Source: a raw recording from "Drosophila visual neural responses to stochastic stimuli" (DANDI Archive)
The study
The authors image neurons of the motion-detection circuit in the optic lobe of living fruit flies during visual stimulation. They alter ion channel expression in single cell types to ask how the timing of excitatory and inhibitory inputs relates to the speed tuning of direction-selective T4 and T5 cells.

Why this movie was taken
It is one of many recordings collected to measure responses of individual cell types with and without manipulation. This is a control female (Mi4_GC6f, no manipulation listed); other flies carry RNAi against the calcium channel cacophony in Mi4. Mi4 neurons, inhibitory medulla inputs to T4, express GCaMP6f, which brightens as calcium rises. One two-photon fluorescence panel (930 nm excitation). The clip runs 0 to 59.69 s, 195 frames about 0.31 s apart, each averaging 4 raw frames, so faster changes are blurred. Times assume 13 Hz; the series header says 3 Hz, taken as an error. The session used visual stimuli, but what was shown during this excerpt is not stored. Frames appear already motion-corrected (possible black margins or jumps), with 1 px smoothing and fixed contrast; bleaching is uncorrected. Horizontal stripes or uniform flicker are probably stray stimulus light. Scale not recorded; orientation may be rotated or mirrored.

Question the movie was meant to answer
Does calcium signal in control Mi4 neurons change over time during the session, and if so where and with what time course?

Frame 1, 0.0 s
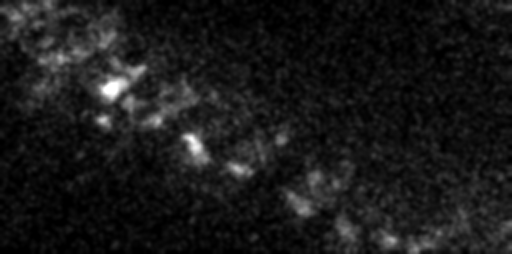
Mi4 neurons are columnar cells of the fly's medulla, roughly one per point in visual space, and they supply GABA to the dendrites of T4, the first direction-selective cells of the ON pathway. In other work, Mi4 depolarises when light increases and responds slowly and in a sustained way. Its delayed inhibition arrives on one side of the T4 receptive field, which helps suppress motion in the non-preferred direction. Depolarisation opens voltage-gated calcium channels, including cacophony, and the calcium that enters drives transmitter release. GCaMP6f reports that calcium. This unmanipulated fly provides the reference for cacophony knockdown, which could change the strength or timing of Mi4 output and so T4's speed tuning.

The Mi4 processes form a broken diagonal band of separate patches, probably the arbors or terminals of neighbouring columns within a medulla layer, although the layer cannot be identified here. GCaMP6f is strongest in two compact processes, one near the upper end of the band and another farther along it, while their neighbours are dim and lacy. These two may hold more calcium, but they may also express more indicator or lie better in the focal plane. One frame gives no baseline, so only brightening or fading over time can show which Mi4 processes are active.

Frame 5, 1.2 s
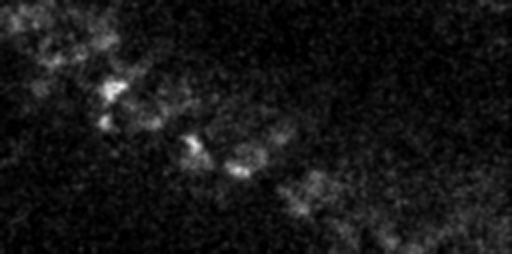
Calcium probably falls together in much of the Mi4 band over this first second, as if a shared input had just passed its peak, although nothing before the first frame shows a rise. GCaMP6f in the strongest process stays high for 0.3 s and is about 30% lower by 1.2 s, and the lacy arbors at both ends of the band and the one toward the second process lose 20 to 30% as well. The second compact process dims clearly only at 1.2 s, and then in its upper part. Farther along, the patch just beyond it gains about 20%, and the next arbor climbs until 0.9 s before it drops.

A fall over this time fits less calcium entry as a depolarisation wanes, with pumps and exchangers clearing calcium and GCaMP6f unbinding it. If so, GABA release onto T4 would probably drop too. Because each Mi4 views its own point in space, some neighbours can follow a different course, and their opposite changes make bleaching or a general drop in excitation an incomplete explanation. Small focal movement cannot be excluded over so few frames.

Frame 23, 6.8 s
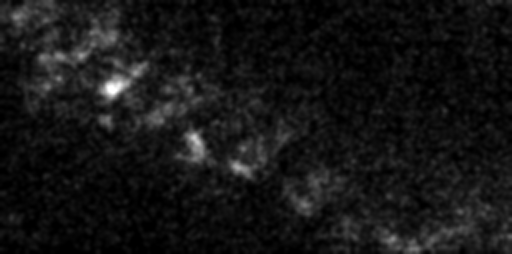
Calcium in the strongest Mi4 process probably climbs back by about a fifth, while most processes farther along the band decline. GCaMP6f in the strongest process stays roughly level until about 3 s, strengthens to its highest around 5.8 s, then eases by 6.8 s. The second compact process is fullest around 3 to 4 s and weaker again by the end. The patch just beyond it dims by about 4 s and stays low, and the arbor farther along loses about a third of its signal. The small spot beside the strongest process peaks near 3.4 s and then falls by about half.

This recovery argues against bleaching as the cause of the earlier decline in the strongest process. If the changes are calcium, neighbouring Mi4 cells are being driven at different times, as expected when each column sees its own point in space, and GABA release onto T4 would shift among columns accordingly. A rise over seconds suits the sustained Mi4 responses known from other work. The changes are modest, so slow uneven movement remains possible, but no shared onset suggests a full-field light response here.

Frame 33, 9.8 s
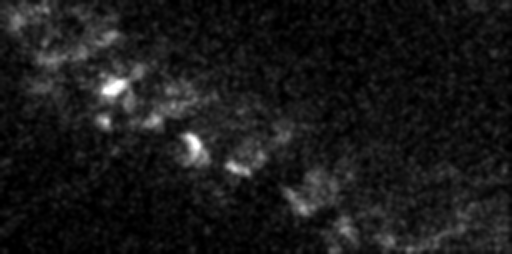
Calcium probably rises across the whole visible Mi4 band in the last 0.6 s, after nearly three seconds without a lasting trend in most processes. At 9.5 s GCaMP6f is already climbing in the second compact process, the small spot, the lacy arbors and the arbor farther along. By 9.8 s every process has gained, by about 20% in the strongest process and at the upper end, and by about half in the second process and the arbor farther along.

A light increase reaching many columns could have depolarised these cells together and opened their calcium channels, raising GABA release onto T4. GCaMP6f can rise this quickly. The unequal gains argue against a simple increase in excitation, and the dark background outside the tissue does not rise with them, so stray stimulus light is an unlikely cause. A brief movement into focus is not excluded by one step. A sustained rise in the coming seconds would favour the sustained response expected of Mi4.

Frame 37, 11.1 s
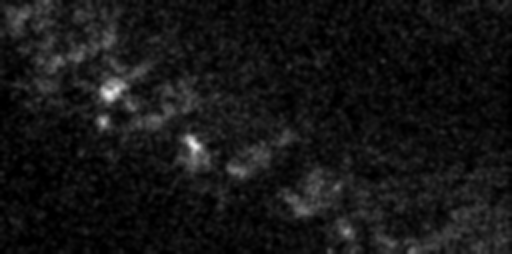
The Mi4 band loses most of its shared gain within about 1.3 s, faster in some processes than in others. GCaMP6f in the strongest process drops within 0.3 s, and the patch just beyond the second process begins to fall in that step and is over 40% below its peak by 11.1 s. The lacy far end of the band stays high until 10.2 s. The second process keeps a strong upper part at 10.2 s and then weakens, with its small changes at 10.5 and 10.8 s within its usual fluctuation. The small spot, the lacy arbor between the two strong processes and the arbor farther along hold most of their gain until 10.8 s and then fade.

A brief calcium rise would do this: channels close as depolarisation ends, calcium is cleared, and GCaMP6f decays over a few hundred milliseconds. GABA release onto T4 would then have risen only briefly in some columns and for about a second in others. A prolonged response to steady light is less likely. Bleaching would not produce such a quick, uneven fall, although slight movement is not excluded.

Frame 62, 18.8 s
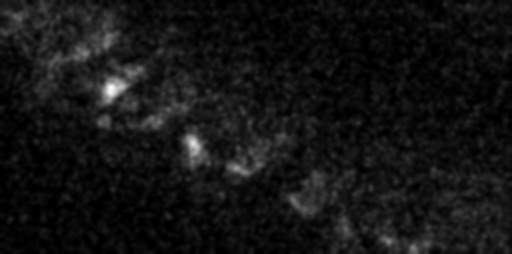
Mi4 calcium probably declines slowly in much of the band over these seconds, but with separate courses in a few processes. GCaMP6f in the strongest process regains some signal by 11.7 s and then stays level to slightly lower. The small spot beside it brightens sharply at 12.0 to 12.3 s, with a smaller gain in the lacy arbor toward the second process. The spot stays bright until about 14.5 s, then drops and ends dim. The arbor farther along fades from 11.7 s to about a third lower by 14.2 s and stays low. The second process fluctuates without a lasting trend, whereas the patch just beyond it starts dim, strengthens near 16 s and holds until about 17.8 s.

If the spot belongs to a separate Mi4 branch or cell, its calcium may have stayed raised for two to three seconds and then been cleared while its neighbour's input changed little. Mi4 is thought to signal with graded potentials, so a standing calcium level could support continuous GABA release onto T4. However, bright baseline GCaMP6f may only reflect high expression, and uneven movement could contribute. No shared rise marks a response to light in this interval.

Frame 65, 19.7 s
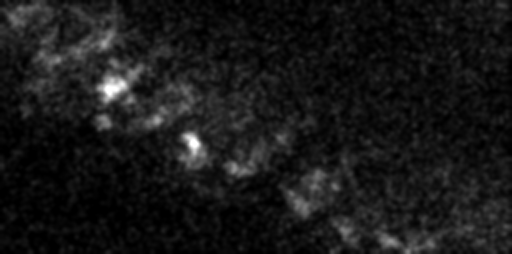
Mi4 calcium probably rises again across nearly the whole band, about 10 s after the previous shared gain. GCaMP6f in the strongest process changes little until 19.1 s, then climbs through 19.4 s to a brighter, broader signal at 19.7 s. The second process, the small spot and the arbor farther along strengthen over the same two steps, as do the lacy arbors at both ends and the one between the two strong processes. The patch just beyond the second process peaks at 19.4 s and does not share the final gain. The tissue-free background stays dark, so stray stimulus light is an unlikely cause.

A light increase covering many columns could depolarise these cells together, and GABA release onto many T4 cells would then rise. The gain at 9.8 s had the same breadth and the same onset over about 0.6 s, which makes a shared input more likely than chance fluctuation. The patch's weak response shows that the gain is not one uniform brightening, as a change in excitation would be. Whether it lasts should show how long the input persists.

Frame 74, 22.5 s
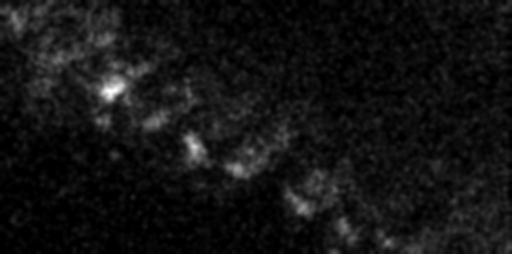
The shared Mi4 gain seen at 19.7 s wanes unevenly over the next three seconds, more slowly than the brief gain at 9.8 s. In the second compact process, GCaMP6f stays above its earlier level until about 20.9 s, then weakens and is clearly dimmer by 22.2 to 22.5 s. The arbor farther along holds its gain until about 21.2 s before it eases. The lacy arbor between the two strong processes and the far end of the band also lose signal. The strongest process gives up some of its breadth but then holds nearly level, and the patch just beyond the second process ends as bright as before or slightly brighter.

GCaMP6f itself decays within a few hundred milliseconds, so a fade over seconds would mean that calcium entry is tapering off, perhaps as depolarisation wanes in some columns before others. GABA release onto their T4 targets would then decline gradually. Bleaching alone would not spare the patch. Slow focal drift is not excluded, but the arbors fade at different times without a matching, progressive change in the second process's shape. No stimulus-locked response can be claimed without a stimulus record.

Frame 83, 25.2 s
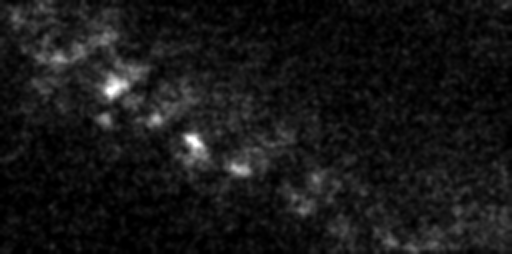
Mi4 calcium probably recovers in the second compact process while a neighbouring arbor farther down the band stays low. In the second process, GCaMP6f is low at 22.8 s, strengthens from 23.1 s to a first peak at 23.7 s in both its upper and lower parts, eases at 24.3 s and is strong again by 25.2 s. The patch just beyond it gains about a quarter by the end, and its lacy extension also ends slightly stronger. The strongest process dips at about 23.4 s and regains its signal by the end. The arbor farther along dims by 22.8 s and does not clearly recover.

These opposite courses argue against a shared change in excitation or a full-field response. Renewed depolarisation in one or two columns could reopen calcium channels there and raise GABA release onto T4 while another column's input stays low. The second process gains along its whole length, which is easier to explain by calcium than by a shift that brings one part into focus, although uneven movement remains possible.

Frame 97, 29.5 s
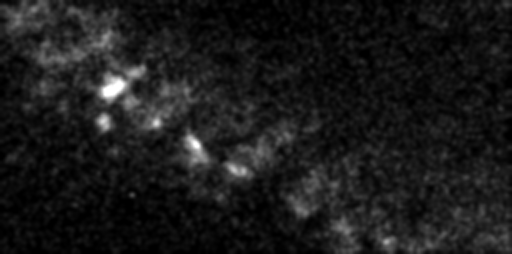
Mi4 calcium probably rises twice across many columns, first at about 27.4 s and again at 29.5 s. GCaMP6f in the strongest process is modest at 26.8 s. By 27.4 s it is stronger there and in its side branch, the small spot, the lacy arbors, the second process, the patch with its extension and the arbor farther along. The patch loses its gain by 28.0 s and the farther arbor fades, while the strongest process and the lacy arbor between the strong processes stay high for longer. After a dip around 28.9 to 29.2 s, the strongest process, its branch, the small spot, the patch and the lacy arbors at both ends all brighten together at 29.5 s. The second process has barely gained by then.

Two depolarisations shared by many columns would fit, each raising GABA release onto their T4 targets. The second falls about 10 s after the gain at 19.7 s, which itself followed the gain at 9.8 s by about 10 s, so an input that repeats at that interval is plausible. The 27.4 s gain is as large but does not fit the interval, so a separate input or movement of the fly's brain may have produced it.

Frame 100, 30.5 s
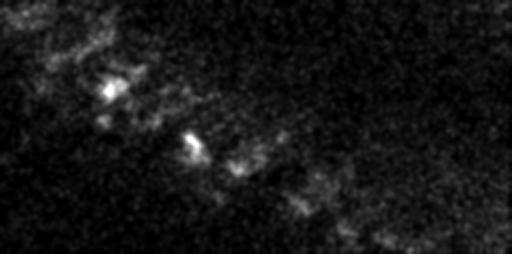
The Mi4 gain that began at 29.5 s reaches the second compact process slightly later and lasts longer there than in the strongest process. GCaMP6f in the strongest process and its side branch stays high at 29.8 s and then falls by about 15%. The small spot fades from the start, and the lacy arbor toward the second process thins. The second process strengthens at 29.8 s and is brightest at 30.5 s. The patch beyond it peaks at 29.8 to 30.2 s and dims only at the end.

If this is calcium, depolarisation wanes in some columns while it is still building or holding in the next, so GABA release would shift between their T4 targets. The speed suits GCaMP6f. A pattern moving across neighbouring columns could produce such a delay, but the difference rests on only a few frames, and each frame fluctuates by about 7 to 9% in these two processes. Tilting or uneven movement is therefore not excluded.

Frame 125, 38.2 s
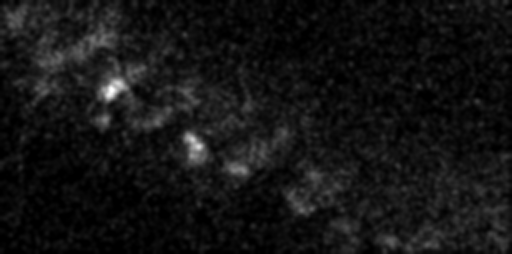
Mi4 calcium probably rises briefly in several columns twice and then declines slowly across much of the band. GCaMP6f gains together at 31.1 s and again at 32.9 to 33.2 s in the second process, the patch with its lacy extension, the arbor farther along and the upper end of the band, and the strongest process's side branch brightens too. The strongest process drops abruptly at 33.5 s and stays low until about 34.8 s, while the second process is strong at 34.2 to 35.1 s. The strongest recovers by 36.0 to 37.8 s and eases again at 38.2 s. By then the second process, the patch, the farther arbor, the small spot and the lacy arbor between the strong processes are all weaker than at 33 s.

Short depolarisations could explain the two gains, and a lack of further drive would let calcium entry and GABA release onto T4 decline. For about a second the two strong processes again follow different courses, as separate column inputs would produce. Slow bleaching or movement could contribute to the late decline. Nothing here marks a sustained light response.

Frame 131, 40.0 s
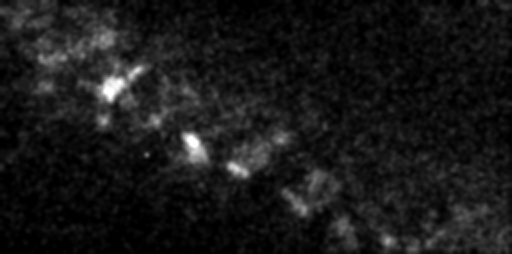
Mi4 calcium probably rises across the whole visible band at the end of this interval, reversing the decline seen by 38.2 s. GCaMP6f in the strongest process stays subdued through 39.4 s, then climbs over two steps to a bright core at 40.0 s, with its side branch clear. The second process strengthens from 39.1 s and is brightest at the end. The patch beyond it, the arbor farther along, the small spot, the lacy arbor between the strong processes and the arbors at both ends also gain, by roughly 35 to 70% over their level a second earlier.

This recovery makes bleaching an unlikely cause of the earlier dimming. Shared depolarisation would open calcium channels and raise GABA release onto many T4 cells. Broad gains at 9.8, 19.7, 29.5 and now 40.0 s are about 10 s apart, which suggests a repeated input, although the one at 27.4 s does not fit. The dark background outside the tissue barely changes, so stray light cannot add this signal. Periodic movement could keep the same rhythm, but in-plane position is steady and all parts of the band brighten together.

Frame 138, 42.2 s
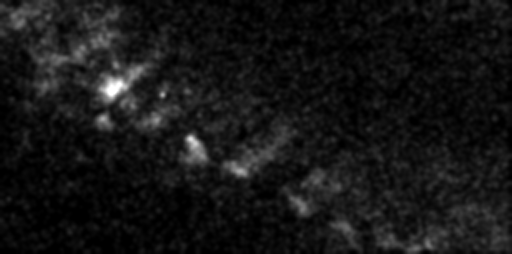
The Mi4 gain that appeared at 40.0 s peaks at 40.3 s in the strongest process, its side branch, and the lacy arbors at both ends, then wanes unevenly, with a second surge farther along the band. GCaMP6f in the strongest process stays high with small fluctuations, and its side branch falls from its peak by 40.9 s but remains bright. The second process keeps a strong upper part through 41.5 s, then dims over two steps. The patch beyond it dips at 40.6 to 40.9 s, then surges at 41.2 to 41.5 s together with its extension and the arbor farther along, to a higher level than at 40.0 s. Those processes fall again by 42.2 s, while the small spot holds roughly level.

This persistence resembles the gain at 19.7 s more than the brief one at 9.8 s. Calcium entry that continues and then tapers as depolarisation wanes would fit, with GABA release onto T4 following. The later surge suggests further input to some columns only, as a pattern crossing the visual field could give. Uneven movement is a less complete explanation, because the surge spans separate processes while the strongest one stays level.

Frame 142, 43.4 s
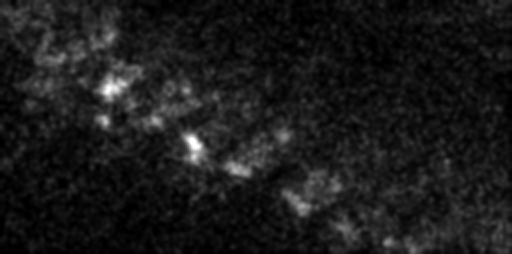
Calcium probably rises again in the middle of the Mi4 band while it falls in the strongest process. GCaMP6f in the strongest process stays high through 42.8 s, then drops by about 20% within 0.3 s and remains lower, with its side branch also dimmer. The second process reverses its recent decline at 42.8 s and is brightest at the end. The patch beyond it brightens briefly at 42.5 s, falls back and gains again at 43.4 s, when the arbor farther along and the lacy arbor between the strong processes also strengthen.

Waning depolarisation in one column and renewed calcium entry in several neighbours would shift GABA release between their T4 targets, and GCaMP6f can follow changes this fast. A common drive, a change in excitation or bleaching does not easily explain opposite courses. The gain involves several separate processes along the band, so it favours local visual or circuit input over a shift that affects one process, although uneven movement is not excluded.

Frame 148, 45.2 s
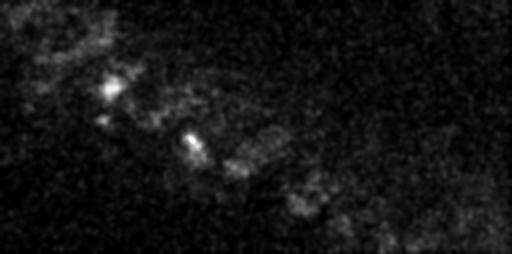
Calcium in the second Mi4 process and its neighbours probably stays high for about a second and then tapers, while the strongest process stays at its lower level. GCaMP6f in the second is strongest at 43.7 to 44.3 s, then weakens gradually, its bright upper part smaller by 45.2 s. The lacy arbor between the two, with its bright knot, the patch beyond the second process and the arbor farther along all peak at or near 43.7 s and then lose signal, with the patch fluctuating on the way down. The strongest process gains briefly at 43.7 s but remains about a fifth to a quarter below its 42.8 s level, so the two strong processes stay at opposite levels for over a second.

Waning depolarisation would reduce calcium entry in these columns, and GABA release onto their T4 targets would fall with it. The slow taper outlasts GCaMP6f's own decay, so it would reflect declining entry rather than sensor lag. The persistent difference between the strong processes fits separate column inputs. Focal drift is not excluded, and this middle-band rise does not reach the strongest process, so it is not a full-field response.

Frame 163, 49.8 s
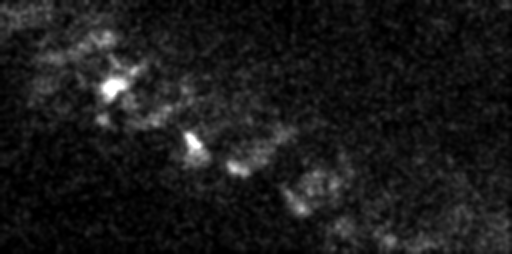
Mi4 calcium probably rises across the whole visible band within the last 0.6 s, after four seconds of fluctuation. GCaMP6f in the strongest process falls at 45.5 s to its lowest level so far and recovers by 47.1 to 47.7 s; the second process dips at 46.5 to 46.8 s and also recovers. The strongest is lower again by 48.6 to 49.2 s. At 49.5 s almost every process begins to gain, and by 49.8 s the strongest process, the second and the arbor farther along are 40 to 50% above their level of the previous second, with the lacy arbors and small spot also brighter. The patch gains more modestly. The tissue-free background stays dark.

A shared depolarisation would open calcium channels in these cells and raise GABA release onto their T4 targets. Broad gains have now come at 9.8, 19.7, 29.5, 40.0 and 49.8 s, so an input repeating about every 10 s is probable, although the 27.4 s rise falls outside it. Unequal gains argue against a change in excitation. Periodic movement remains a weaker alternative, and without a stimulus record the source of the rhythm is unknown.

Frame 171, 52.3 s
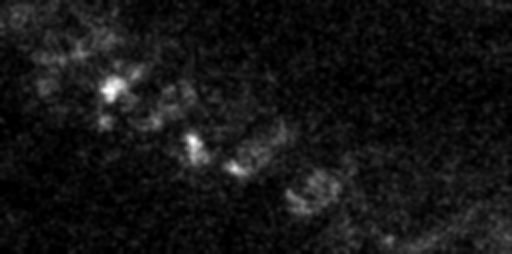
The Mi4 gain seen at 49.8 s tapers over about two and a half seconds, at different rates in neighbouring columns. GCaMP6f in the strongest process is high through 50.5 s, then eases to a lower plateau and falls further at 52.3 s, with its side branch fading only at the end. The second process stays strong through 50.8 s, then weakens and ends narrower. The lacy arbors at both ends lose their gain by the end. The patch beyond the second process declines modestly with small fluctuations. The arbor farther along stays at its peak until 50.8 s and is still clearly above its earlier level at 52.3 s, when its ring is easy to see.

The two strong processes taper much as they did after 19.7 and 40.0 s, which fits calcium entry declining as a shared depolarisation wanes, with GABA release onto T4 falling too. The slower decline in the farther arbor, which also held its gain for longer than the strongest process after 9.8 s, suggests a longer input or slower calcium clearance in that column. The similar decays support a repeating response, though periodic movement is not fully excluded.

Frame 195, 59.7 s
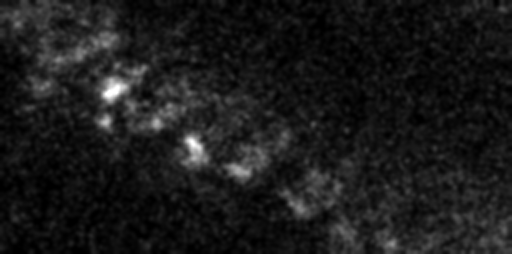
Calcium in Mi4 processes probably declines across several columns, interrupted by a brief gain, and begins to rise again in the last frame. GCaMP6f gains modestly at 54.8 to 55.1 s in the two strong processes, the side branch, the small spot and the patch, then falls by 56.0 s. The arbor farther along keeps its earlier gain until about 54.8 s, loses its ring by 56.0 s and returns only near its average by 58.5 s. The second process recovers by 58.5 s, whereas the strongest stays near or just below its usual level. The small spot and the lacy arbor between the strong processes stay weak around 57 s, then brighten sharply at 59.7 s, when the lower second process and the far end of the band also gain.

Shared depolarisation would reopen calcium channels and raise GABA release onto T4. The late gain falls about 10 s after the rise at 49.8 s and extends the spacing of those at 9.8, 19.7, 29.5 and 40.0 s, although only its first frame is seen and the smaller gain at 54.8 s falls outside it. The recovery argues against bleaching as the cause of the dip. A repeated input is therefore probable, but without a stimulus record no visual response is established.

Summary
Mi4 cells report local light level through one cell per visual column. In other work, light increases depolarise them with slow, low-pass kinetics [PMC7069908], calcium entry drives GABA release, and this inhibition shapes direction selectivity in T4. Here GCaMP6f stays above background in a chain of Mi4 arbors throughout, possibly because of standing calcium, high expression or both. Two compact processes remain strongest from 0 to 59.7 s.

Repeated rises are superimposed on this level. Nearly the whole band brightens together at 9.8, 19.7, 29.5, 40.0 and 49.8 s, and a further rise begins at 59.7 s; a similar one at 27.4 s falls outside this series. Each of the regular rises builds over about 0.3 to 0.6 s. On average GCaMP6f stays about 20% up for the first second and a half, most of the gain is gone by two to three and a half seconds, and it is back to baseline within five to seven seconds. The arbor beyond the patch gains most and declines slowest. Neighbours also diverge, most clearly at 34.2 to 34.8 s and 43.7 to 44.9 s, when the second process is strong and the strongest is low. If these changes are calcium, GABA release onto T4 probably rose and fell with them.

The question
Yes: GCaMP6f signal in these control Mi4 neurons changes over time. The main change is a shared rise about every 10 s across the band, with onset in about half a second and decay over two to several seconds. Local changes lasting one to three seconds are added in single processes. There is no large lasting trend in the strongest process. The second process and the patch beyond it drift upward by roughly a fifth over the clip, whereas the small spot, the lacy arbor toward the second process and the two ends of the band drift downward, which may be partly bleaching or drift.

Calcium is the better explanation of the shared rises. They are unequal among processes, the dark background barely changes, in-plane position is steady, the arbors do not sharpen as they brighten, and the pattern of the band hardly changes through the clip. Movement out of the plane cannot be excluded entirely. Without a stimulus record, no rise can be called a visual response.

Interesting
First, the rhythm near 10 s suggests a repeated stimulus; an internal state or periodic movement is less likely. Confidence that the rhythm is real is moderate to high, and that it is visual is moderate. The 27.4 and 54.8 s gains do not fit, and the period depends on the assumed 13 Hz. If it is visual, the fall within seconds suggests a brief or moving stimulus rather than steady light, because Mi4 holds its response to steady light in other work. Stimulus timestamps would test it.

Second, adjacent processes take different courses, especially near 34 and 44 s, possibly because columns receive separate input. Confidence is moderate, since uneven movement could contribute. Mapping receptive fields and imaging several planes with a calcium-insensitive red marker would help.

Third, the same two processes remain brightest throughout. They could hold more resting calcium, or simply more indicator. The strongest reaches the display limit at its peaks, so its gains are underestimated. Ratiometric or lifetime calcium imaging in darkness, compared with cacophony-knockdown flies, could separate these explanations.

